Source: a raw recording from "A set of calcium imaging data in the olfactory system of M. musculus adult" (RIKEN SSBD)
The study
The authors use two-photon GCaMP imaging in living adult mice to record sensory neuron cell bodies, their axon terminals in glomeruli, and mitral/tufted cell dendrites and cell bodies. The collection compares activity during nasal airflow and during odors at several dilutions.

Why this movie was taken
It is trial 4 at airflow rate 200 (probably mL/min) in field posterior3, one of repeated trials at rates including 50, 100, 200 and 300. It films mitral/tufted cell dendrites in olfactory bulb glomeruli; the GCaMP variant, mouse line and anaesthesia are not given. Both panels show the same 509 x 509 µm field (1.99 µm per pixel). Left: GCaMP fluorescence, gray, lightly smoothed. Right: dF/F against the mean of 0-9 s, 4 µm blur: black no change, red +30%, yellow +80%, white +150% or more, blue -25%, cyan -50%. There are 104 frames, 0.429 s apart, 0.0-44.2 s, 3-frame running mean. Stimulus times are not recorded; an onset near 13 s is only inferred from sampled trials of the series, and no offset is given. There is no motion or bleaching correction, the detector offset is not subtracted, and single sniffs cannot be resolved; fast flicker or banding may be aliasing.

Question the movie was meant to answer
Does calcium signal in mitral/tufted dendrites change during nasal airflow at this rate, and if so where, when and in which direction?

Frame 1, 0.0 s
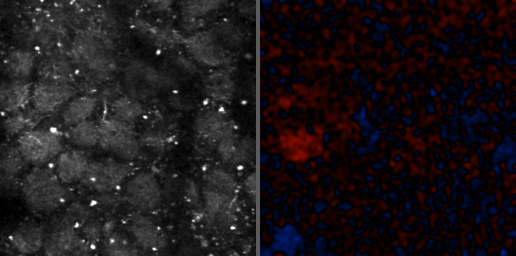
Mitral and tufted cells, the output neurons of the olfactory bulb, are filmed here at their apical dendritic tufts, where GCaMP reports calcium. Each tuft branches within a glomerulus, a ball of neuropil that receives axons from sensory neurons expressing the same odorant receptor. The rounded territories here, roughly 55 to 90 µm across, are such glomeruli, with a few brighter dendritic strands; the dim lanes between them probably hold juxtaglomerular cell bodies and vessels. Sensory axons release glutamate onto the tufts, depolarization admits calcium, and local interneurons can inhibit both tufts and axon terminals. In other work, breathing-locked bulb activity is traced mainly to the sensitivity of olfactory sensory neurons to air pressure (PMC8007577), so airflow alone could excite some glomeruli and, through interneurons, suppress others.

This frame lies within the baseline, well before the inferred onset, and the network is already unevenly active. One glomerulus with bright strands averages about 12% above its own baseline mean, while another, in the corner further along the same side of the field, sits about 8% below; most others lie within a few percent. Because these differences follow glomerular outlines, they probably reflect spontaneous or breathing-driven input to individual glomeruli, though slow drift is possible. Any airflow response must exceed this ongoing fluctuation.

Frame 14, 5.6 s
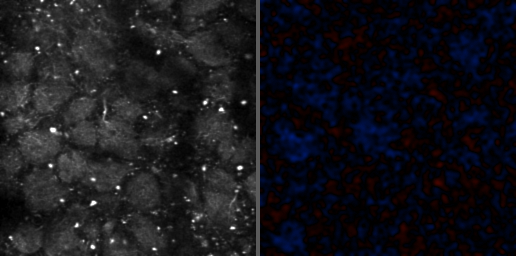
Individual glomeruli keep fluctuating on their own schedules during the baseline, with no field-wide response. In the glomerulus with bright strands, the initial calcium elevation is gone by 0.9 s; its tufts sink to about 7% below baseline at 3.4 s, return near it by 4.7 s and dip again now. The corner glomerulus rises to about 10% above its mean at 3.0 s and is low again now, and the central one, just below the vertical bright process, sinks to about −6% around 4.7 to 5.1 s. These reversals make slow drift, which I allowed for earlier, a poor explanation.

Adjacent glomeruli can also move in opposite directions, as at 0.9 s near the edge of the field, where one stands about 8% up and the next about 7% down; this argues against a common brightness change. Tufts within one glomerulus share sensory input and, in other work, are coupled by gap junctions and glutamate spillover, which probably explains why whole glomeruli change together. Fading excitation or local inhibition could produce the dips, but aliased breathing rhythms could also contribute. Most excursions are only about 5 to 10%, so an airflow response should be larger or more sustained.

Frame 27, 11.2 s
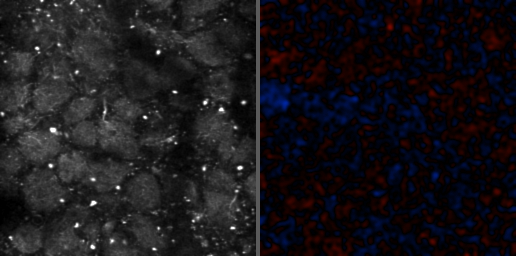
Before the inferred airflow onset, several glomeruli briefly become active together. From 6.0 to 7.7 s, mitral and tufted tufts in the central glomerulus swing from slightly below baseline to about 13% above it. The bright-strand glomerulus and a distant one across the field, both low at 5.6 s, rise more weakly at 7.3 s, to about 5%, while many others stay near baseline. The rise has largely faded by 8.6 s. A shared drive, perhaps a deeper breath, probably reached a subset of receptor channels, though aliased breathing could also give this pattern. Synchrony alone therefore cannot identify an airflow response; repeat trials of this field show no matching rise at this time, as expected of spontaneous activity.

Activity then becomes local again. A small glomerulus beside the central one is raised by about 10% from 9.4 to 10.3 s without its larger neighbour following strongly, then returns near baseline. At the field edge, a glomerulus that rose about 7% at 7.3 s is now about 7% below baseline, while the one next to it stays mildly raised. Withdrawn excitation or interglomerular inhibition could explain this contrast. No sustained response has begun.

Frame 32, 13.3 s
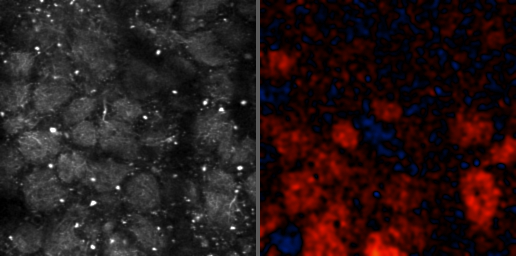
Many glomeruli are now excited together, probably the start of the airflow response, since the jump comes at the inferred onset near 13 s. From 12.0 to 12.9 s the bright-strand glomerulus and one at the nearby edge rose by about 9 and 14%, and the large glomerulus above the corner by a few percent, all within or near the baseline range. By 13.3 s, tufts on both sides of the lower half of the field have gained calcium, led by the glomerulus at the near border at about 27%, with several others at 15 to 18%, more widely and steeply than at 7.3 s. Three repeat trials at this rate begin in the same way at the same time, so the drive is tied to the stimulus and a chance deep breath is unlikely. The running mean blurs the exact onset.

Mechanically excited sensory axons probably drive these tufts, though odor traces in the air remain possible. The response is selective: the small glomerulus beside the central one rises to about 16%, while the central one stays just below baseline. The corner glomerulus, at about −5%, is no lower than its baseline dips, so no suppression is yet evident. Glomeruli toward the opposite end of the field barely respond.

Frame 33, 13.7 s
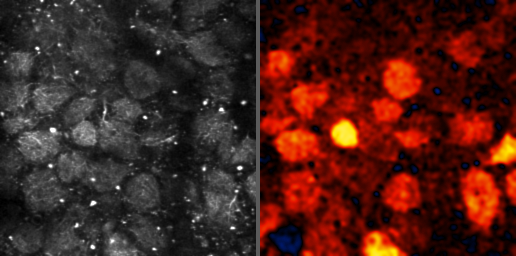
The excitation is now surging and spreading, well beyond the baseline swings, which strengthens the case for an airflow response. Within one frame, mitral and tufted tufts in the small glomerulus beside the central one climb from about 16% to 90%, and the far-edge glomerulus and the one at the near border reach about 67%. A round glomerulus farther up the field, near baseline at 13.3 s, jumps to about 40% and now stands out in raw GCaMP fluorescence, and an elongated one toward the far upper edge reaches about 20%. The upper field is thus a slightly later responder, probably because its receptor channels have longer latency or weaker drive.

Neighbours still differ. The central glomerulus has swung from just below baseline to about 16% above it, so any inhibition there was brief or is now outweighed, while the small glomerulus beside the vertical process already reaches 34%. The corner one stays about 5% below baseline, and the neuropil beside it, raised at 13.3 s, has stopped rising. Receptor channels probably differ in mechanical sensitivity, latency and local inhibition, although odor traces could also recruit them selectively.

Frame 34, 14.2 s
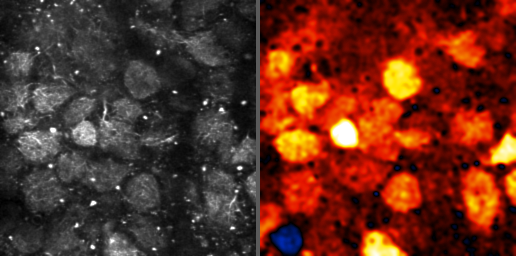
The airflow response is still building, and tufts in most visible glomeruli are gaining calcium together. The small glomerulus beside the central one climbs from about 90% to the 150% display ceiling, the round one from about 40% to 85%, and the bright-strand one and its strand-rich neighbour both reach about 70%. The far-edge and near-border glomeruli exceed 100%. The central glomerulus more than doubles to about 40%, and the elongated one toward the far upper edge does the same. These are slower responders, perhaps with weaker sensory drive or early inhibition that excitation has overcome. Continued input and slow GCaMP kinetics probably both contribute to the climb, and the running mean stretches it.

Growth is uneven: the large glomerulus above the corner gains only slightly, to about 30%. The corner glomerulus falls to about 12% below baseline, past its baseline dips, as most of its neighbours stay active or strengthen. Its fall now, with excitation already widespread, would fit airflow-recruited interglomerular inhibition, although withdrawn sensory input remains possible.

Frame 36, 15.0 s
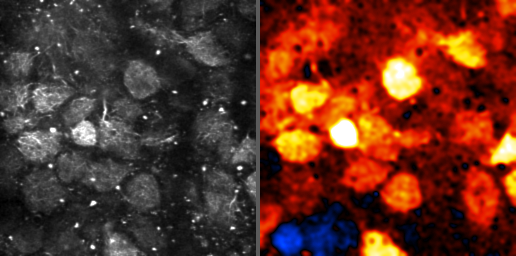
The airflow response has passed from shared build-up into divergence: some tufts are still gaining calcium while others already lose it. The round glomerulus climbs from about 85% to 127%, and the elongated one toward the far upper edge from 43% to about 70%. The central glomerulus gains slightly, to about 50%, and the small one beside it is at its peak, beyond the display ceiling and probably near 220% judging by its raw fluorescence. Meanwhile the far-edge and near-border glomeruli slip back after 14.6 s, the large one above the corner falls from about 32% to 17%, and the small one beside the vertical process from 46% to 20%. Opposite changes within a second argue against one common drive; adaptation, inhibition or different breathing phases could each end the early responses.

Suppression also spreads. The neuropil beside the corner glomerulus, about 13% up at 14.2 s, drops below baseline by 14.6 s and reaches −9%, while the corner reaches about −21%. The corner falls just as far in repeat trials, so this is part of the stimulus response. Because the dip follows the excitation, airflow-recruited inhibition through periglomerular or short-axon cells could cause it. Lost glutamate input would look the same, and in other work calcium suppression in these cells nearly always came with reduced glutamate (PMC8059884).

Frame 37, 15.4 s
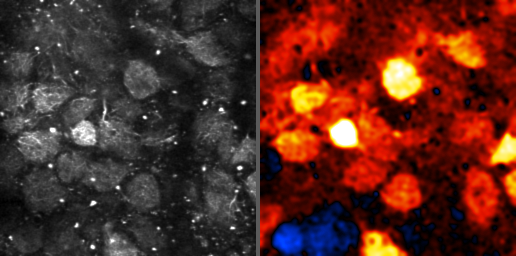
The airflow response is now past its peak in many glomeruli, and activity is narrowing onto a few strong ones. Tufts in the central glomerulus lose calcium, from about 50% to 35%, the elongated upper glomerulus slips from about 70% to 54%, and the bright-strand one falls from about 75% to 50%, faster than its strand-rich neighbour, which goes from about 93% to 76%. The central and elongated glomeruli were slow to rise, so late recruitment does not mean a lasting response. The round one eases to just under 120%. The small glomerulus beside the central one stays above the 150% display ceiling, but its raw fluorescence has also begun to fall.

Sensory drive is probably weakening through adaptation, or through GABA and dopamine acting on axon terminals, with the strongest inputs resisting longest. A passing breath phase could also produce this dip.

The corner glomerulus remains about 22% below baseline and its neighbouring neuropil about 10%, with no rebound as excitation eases. Slow inhibition or sustained loss of tonic input would fit, though one frame cannot separate them.

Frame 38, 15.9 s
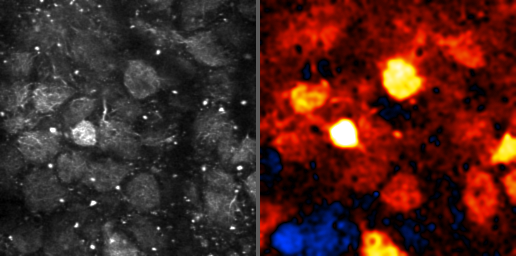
Calcium is now draining from most of the recruited glomeruli, leaving the airflow response concentrated in a few. Tufts in the bright-strand glomerulus fall from about 50% to 22%, fast enough to suggest that their input has largely stopped and that calcium clearance and GCaMP decay set the pace. The central and elongated upper glomeruli lose roughly another 40%, and the strand-rich neighbour of the bright-strand one weakens more slowly, from about 76% to 62%.

The small glomerulus beside the central one remains above 150%, and the round one eases only slightly, to just over 100%. The far-edge glomerulus loses about a fifth of its signal, to about 90%, and the near-border one about a seventh, to 75%. These losses are much slower than in the bright-strand tufts, so a field-wide stop is unlikely; the persistent receptor channels probably still receive strong input or adapt more slowly.

Suppression in the corner and adjoining neuropil barely changes as nearby excitation fades. It therefore does not track its neighbours moment by moment, but inhibition driven by the remaining active glomeruli or lost tonic input could sustain it.

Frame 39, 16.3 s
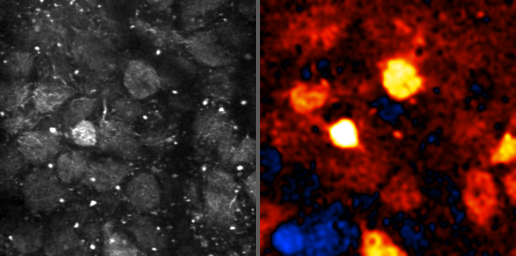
The airflow response keeps contracting onto a few glomeruli, and some tufts are now slipping just below their baseline. The elongated upper glomerulus falls from about 32% to 12%, nearly merging with the neuropil around it, the bright-strand one halves to about 11%, and its strand-rich neighbour weakens to about 46%. The round glomerulus stays near 100% and the small one above 150%; the near-border one eases to 69%, and the far-edge one falls faster, from 89% to 69%. This widening gap suggests that the persistent channels still receive sensory input rather than merely showing slow GCaMP decay.

The small glomerulus beside the vertical process, between the round and central ones, now averages about 4% below baseline, with patches near −10%, although its tufts were about 45% above it at 14.2 s. Lateral inhibition driven by its strongly active neighbour could explain this. However, the large glomerulus above the corner also slips to about baseline after its early excitation, so waning input or a breathing-phase trough remains possible. These shallow dips are within the baseline range; the corner suppression remains deeper and steady.

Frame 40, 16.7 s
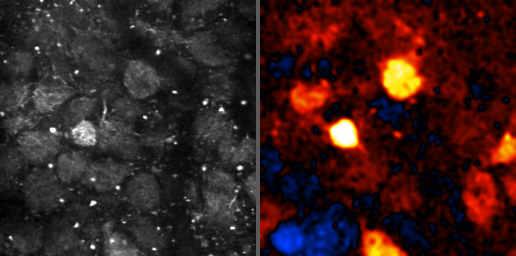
The airflow response is still winding down, and early responders now dip slightly below baseline as whole glomeruli. The large glomerulus above the corner, about 32% up at 14.2 s, now averages about 3% below baseline, and the edge glomerulus that reached about 65% at 14.2 s has slipped just as low. GCaMP decay alone would only return tufts to baseline, so this undershoot probably reflects delayed inhibition or a loss of tonic sensory input. It is no deeper than baseline fluctuations elsewhere, so a breathing-phase trough remains possible.

The persistent group is thinning too. The far-edge glomerulus slips from about 69% to 55%, the near-border one to about 64%, and the strand-rich neighbour of the bright-strand one to about 39%. The round glomerulus stays near 90%, and the small one remains mostly above the 150% display ceiling, although its raw fluorescence has clearly declined from its peak. Sensory drive is probably lasting longest in these two channels. The corner suppression is unchanged at about −21%.

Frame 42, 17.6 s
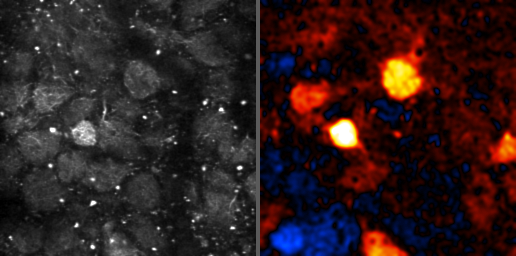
The airflow response keeps shrinking, because tufts that had stayed moderately active are now losing calcium. The large glomerulus next to the far-edge one falls from about 23% to 10% in two steady steps, and a fainter round one in the lower field drops from 11% to about baseline. Halving within about a second fits input that has mostly stopped, at least for now, leaving calcium clearance and GCaMP decay, although the running mean blurs the true rate.

The strong channels weaken more slowly: the round glomerulus eases from 90 to 80%, the far-edge one to about 47%, the near-border one from 64 to 48%, and the small one still sits near the display ceiling. With the same indicator throughout, these different decay rates favour persisting sensory input there, though higher calcium loads could also prolong their signal.

The shallow undershoot above the corner lasts through this interval, at about −5%, and repeat trials show it too, making a single breathing-phase trough less likely than sustained inhibition or lost tonic input. The corner suppression barely changes.

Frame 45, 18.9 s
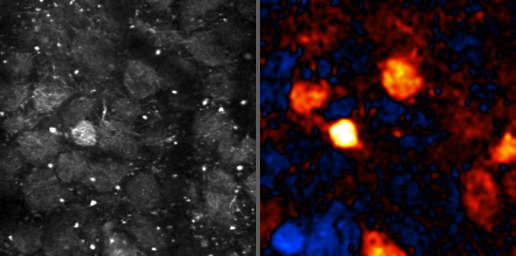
The airflow response is no longer a simple decay: several glomeruli are re-excited while others fade. Tufts in the large glomerulus next to the far-edge one, lowest at 18.0 s, climb from about 9% to 17% in successive frames, as the far-edge one gains from 46 to about 53%; the strand-rich neighbour of the bright-strand one and the near-border one also recover by a few percent. Their sensory input has therefore probably paused rather than stopped for good. A new breath or aliased breathing could renew it, as could relief from inhibition, but it reaches only a few channels.

The round glomerulus meanwhile loses calcium steadily, from about 80% to 52%, so its drive is now weakening. The small one is slipping below the display ceiling, well under its peak. Shallow dips of about 5 to 7% lie in territories between these active glomeruli, consistent with lateral inhibition or withdrawn tonic input. The corner stays suppressed, and its neighbouring neuropil deepens very slightly, to about −12%.

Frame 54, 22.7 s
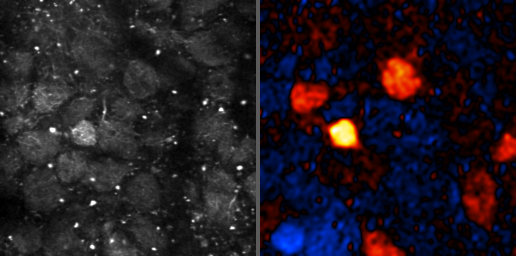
The airflow response is weakening even in its most persistent channels, while a slow alternation runs on top of the decline. Tufts in the small glomerulus beside the central one fall to about 127% at 19.7 s, regain about 138% at 21.0 s and drop to 110% by 22.7 s, and the near-border and far-edge glomeruli fall to about 25%. Adaptation or presynaptic inhibition probably reduces their sensory input; gradual decline alone does not show that the airflow has ended.

The large glomerulus next to the far-edge one peaks near 19% at 19.3 s, fades to 8% by 20.6 s, recovers to 15% by 22.3 s and then slips, a spacing of roughly 3 s. Two of three repeat trials follow nearly the same cycle at the same times, so the rhythm is probably set by the stimulus, perhaps a pulsed or aliased flow, rather than by free-running breathing. The round glomerulus rises slightly around 20.2 to 20.6 s before falling to about 39%, so its decline is not steady.

Shallow dips spread across the lower and middle field by 22.7 s as excitation wanes, so withdrawn tonic input or slow inhibition fits better than inhibition tracking active neighbours. The corner stays suppressed.

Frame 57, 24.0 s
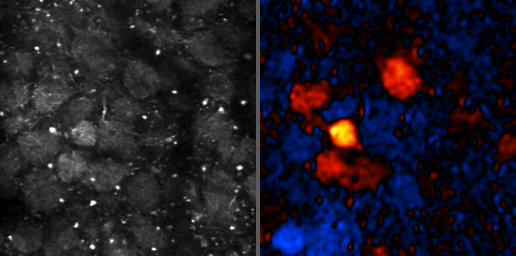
The airflow response collapses and changes hands: the persistent channels lose calcium together while two adjoining glomeruli just below the small bright one are newly excited. Between 23.2 and 24.0 s the small glomerulus falls from 110 to about 69%, the far-edge one from 24 to 10%, the near-border one from 21 to 7%, and the large glomerulus next to the far-edge one drops below baseline; the round one slips only to about 30%. Over the same frames the rounder of the two newcomers, near baseline at 22.7 s, climbs to about 23% and begins to stand out in raw GCaMP fluorescence, while the elongated one reaches about 10%.

Three repeat trials at this rate show the same collapse and the same newcomers within about half a second of this time. The event is therefore tied to the stimulus, and airflow probably ended near 23 s, about 10 s after it began, though no valve time confirms this. The newcomers may give an airflow-offset response, as some juxtaglomerular neurons do when an odor ends (PMC3578271), or be released from inhibition. Their gain as the small glomerulus falls cannot be its blurred light. The corner stays suppressed, and its adjoining neuropil dips slightly deeper.

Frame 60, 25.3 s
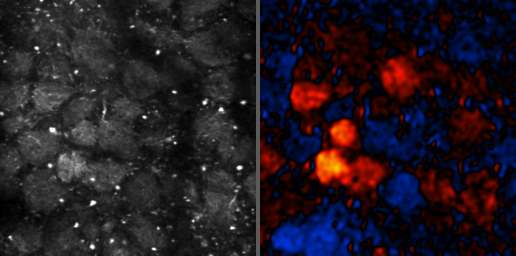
A second, differently distributed wave of excitation is now under way. Tufts in the rounder glomerulus below the small bright one more than double their signal, from about 23% to 54%, overtaking the small one, which falls to around 37%. Its elongated neighbour reaches about 17%, the strand-rich neighbour of the bright-strand glomerulus regains calcium from 15 to 24%, and weak activity of about 8% spreads through the lower field on the far side from 24.9 s. Repeat trials show the same pair rising at this time, the rounder one to about 40 to 50%, so spontaneous input or a chance deep breath is unlikely.

This recruitment, as the first responders decay, probably reflects airflow ending, either directly or through release from inhibition. The large glomerulus next to the far-edge one regains only about 7%, about 3 s after its last peak, while the far-edge one falls to about 7% below baseline.

Inhibition or withdrawn input still acts locally: one round glomerulus beside the newly active tufts darkens as a unit to about −11%, while the corner suppression starts to ease, from −23% to −17%.

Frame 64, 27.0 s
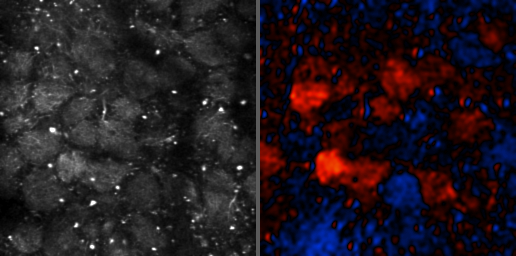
The second wave has already peaked, and the first wave's most persistent channel is falling nearly silent. Tufts in the small glomerulus beside the central one drop from about 37% to 6%. Because calcium and GCaMP can clear this fast here, its long activity probably reflected continuing sensory input rather than slow indicator decay. The rounder glomerulus below it holds just above 50% until 26.2 s, then declines to about 35%, while its elongated neighbour and the strand-rich neighbour of the bright-strand one change little.

Recruitment is not finished: the small glomerulus beside the vertical process rises to about 12% by 26.2 s and stays there, as the round one above it weakens.

The long suppression of the corner glomerulus now lifts quickly, from −17% to about −6%, mostly between 25.7 and 26.6 s, and repeat trials show it easing at nearly the same time. Its adjoining neuropil stays near −12%, so the two are released separately. Airflow ending, with inhibition easing or tonic input returning in the corner channel, would fit. The round glomerulus beside the second-wave tufts stays low, so this recovery is local.

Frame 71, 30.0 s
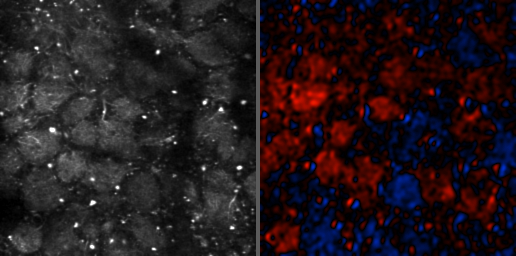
The second wave is decaying, and the corner glomerulus swings from suppression into a rebound. Tufts in the rounder second-wave glomerulus fall from about 35% to 19% by 28.3 s, hover near 20% and reach 13% by 30.0 s, so some input probably lingers. The strand-rich neighbour of the bright-strand glomerulus dips to 17%, peaks near 28% at 29.2 s and then eases.

The corner glomerulus, held down through the airflow response, crosses its baseline near 28.7 s and reaches about 11 to 12% above it. Repeat trials show the same crossing within about a second, so the rebound belongs to the stimulus response. Inhibition lifting from these tufts, or tonic input returning with an overshoot, would fit. The neuropil beside it only shallows, from about −12% to −6%.

Elsewhere activity dips, then partly recovers. The central glomerulus sinks to about −9% at 27.9 s, then nears baseline by 30.0 s, while the small first-wave glomerulus beside it regains about 13% and the one beside the vertical process strengthens to a similar level. These gains are baseline-sized. The round glomerulus beside the second-wave tufts stays near −8 to −12%, so local inhibition or lost tonic input outlasts the excitation there.

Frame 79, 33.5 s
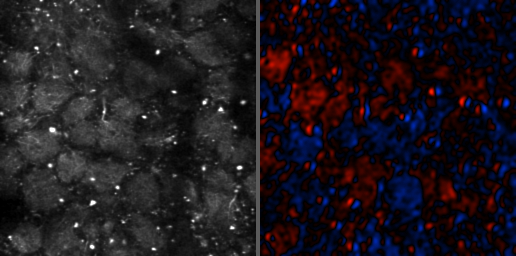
The corner rebound peaks while the remnant of both waves fades and the network settles into small, alternating activity. Tufts in the corner glomerulus climb to about 19% at 32.2 s and fall to 5% by now; repeat trials show a rebound of about 20% at nearly the same time, so it is a delayed part of the stimulus response rather than chance activity. The rounder second-wave glomerulus drops from about 13% to 3%, so its input has largely gone. The small first-wave glomerulus falls from about 13% to slightly below baseline, and the bright-strand one swings from 8% to about −7%.

The central glomerulus sinks to about −7% around 31.3 to 31.7 s, then partly recovers. Meanwhile the round glomerulus above briefly reaches 13%, the pair on either side of the vertical process about 12 to 15%, and the edge one about 17%. Opposite phases in different receptor channels fit aliased breathing input or mutual inhibition, rather than renewed airflow drive.

The round glomerulus beside the second-wave tufts stays about 7% below baseline, and the near-border one also remains 6 to 9% below it, so some former responders are still held down or lack tonic input.

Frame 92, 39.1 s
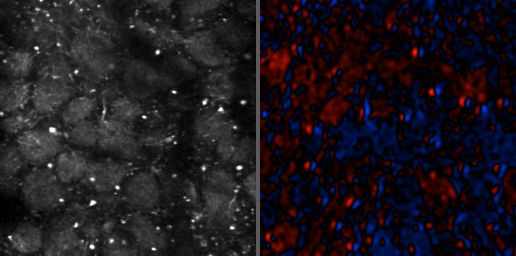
The network remains in small, alternating activity while the last clear suppression lifts, so neither airflow wave is re-emerging. The elongated second-wave glomerulus returns to baseline by 35.2 s. The round one beside it, long held down, eases from about −7% to near baseline by 36.5 s and fluctuates just below it afterwards, although tufts on its other side stay mildly raised. Slow inhibition is probably fading or tonic sensory input returning there, largely independently of those neighbours.

The central glomerulus sinks to about −8% around 35.6 to 36.0 s, reaches baseline at 37.3 s and is low again by 38.6 s. Its dips are unevenly spaced, so aliased breathing may contribute but no regular rhythm is established. The edge glomerulus reaches about 19% at 33.9 to 34.3 s, and during the first trough the glomerulus beside the vertical process and the strand-rich one toward the edge stand at about 10 and 15%; both fade to about 4% by 37.3 s. The glomerulus across the process rises instead to about 9% by 38.6 s, as the edge one regains about 15%. Different breathing phases could explain this, though mutual inhibition may contribute.

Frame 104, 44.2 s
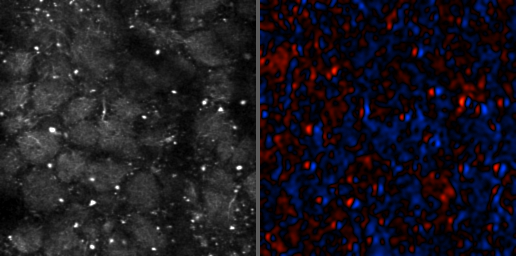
The network ends the recording in small, local fluctuations, with neither airflow wave returning. Tufts in the glomerulus across the vertical process reach about 11% by 40.8 s, dip, return to about 12% at 42.5 to 42.9 s and fade to 4% by 44.2 s. The edge and corner glomeruli peak earlier, near 39.9 s, at about 16 and 10%; only the edge one recovers much, around 42.5 s, so receptor channels still keep separate schedules. These late swings do not recur at matching times in repeat trials, as expected of spontaneous input.

The bright-strand glomerulus dips to about −6% near 41.6 s, then returns to baseline, while its strand-rich neighbour, excited long after the first wave, stays within a few percent of baseline. The central one stays mostly low, deepest at about −8% around 43.3 s, without a clear cycle. Irregular breathing or local inhibition could explain this.

Overall, dendritic calcium rose strongly but selectively from about 13 s, while the corner territory fell below baseline and later rebounded. Airflow probably drove the first wave; the second, which began as the first collapsed near 23 to 24 s, probably marks airflow ending, though no offset time was recorded.

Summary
Mitral and tufted cell dendrites receive sensory axon input in glomeruli, each serving one receptor type, while local interneurons can inhibit both partners. From 0 to 12 s, individual glomeruli fluctuated separately, mostly by 5 to 10%, with a weak shared rise at 7.3 s. From 13.3 s many gained calcium together. At 14.2 s most visible glomeruli were active, and the small one beside the central one passed 150%, peaking near 220% at about 15 s by its raw fluorescence. By 16.7 s activity had narrowed to a few channels, while the corner glomerulus stayed about 21% below baseline. The small glomerulus declined to about 110% by 22.7 s, then collapsed with the other persistent channels around 23.2 to 24.5 s, reaching 6% by 27.0 s. As they fell, two adjoining glomeruli rose, one to about 54% at 25.3 s. The corner was released from about 25 s and rebounded to about 19% above baseline at 32.2 s. Small, local fluctuations remained to 44.2 s.

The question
The movie answers this largely, with help from repeat trials. Dendritic calcium clearly changes, with a rise beginning at 13.3 s, widespread at 14.2 s and far above the baseline swings. Whole glomeruli respond selectively, with the small glomerulus, the round upper one and those at the far edge and near border strongest. Both directions occur: persistent excitation alongside corner suppression. Three further trials at this rate reproduce the onset, the corner suppression to between −20 and −25%, the collapse near 23 to 24 s, the second wave and the corner rebound, so these are stimulus responses rather than chance breaths. They also imply that airflow lasted about 10 s, although valve times are missing. In single trials at rates 50 and 300, the far-edge excitation at 18.4 s was absent and stronger than here, respectively, which suggests that persistence grows with rate, but one trial each cannot establish it. Airflow itself, rather than odor traces carried by it, remains inferred. The undisclosed detector offset makes all percentages lower bounds.

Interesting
1. Two adjoining glomeruli, weak at 14.2 s, lead the second wave at 25.3 s, at the same time in every repeat. They may signal airflow offset or release from inhibition. The event is certain; its cause is not. Trials with varied airflow durations and recorded valve timing would test whether it follows the offset.

2. The corner glomerulus stayed about 22% down for nearly 10 s, then overshot its baseline by about 19% at 32.2 s, while the neuropil beside it never overshot in this way. A round glomerulus elsewhere went from about 50% up to 11% down. Inhibition or lost tonic glutamate could explain both; in other work, calcium suppression in these cells nearly always came with reduced glutamate (PMC8059884). Imaging glutamate or sensory terminals with the dendrites, with local GABA receptor block, would separate these.

3. Response duration varies widely: some tufts halved within a second, while the small glomerulus took about 7 s. Receptor channels may differ in adaptation or mechanical sensitivity. A roughly 3 s cycle in one large glomerulus recurred nearly in phase in two of three repeats, so pulsed or aliased flow may also shape the input. Filtered airflow, recorded breathing and terminal imaging would help.

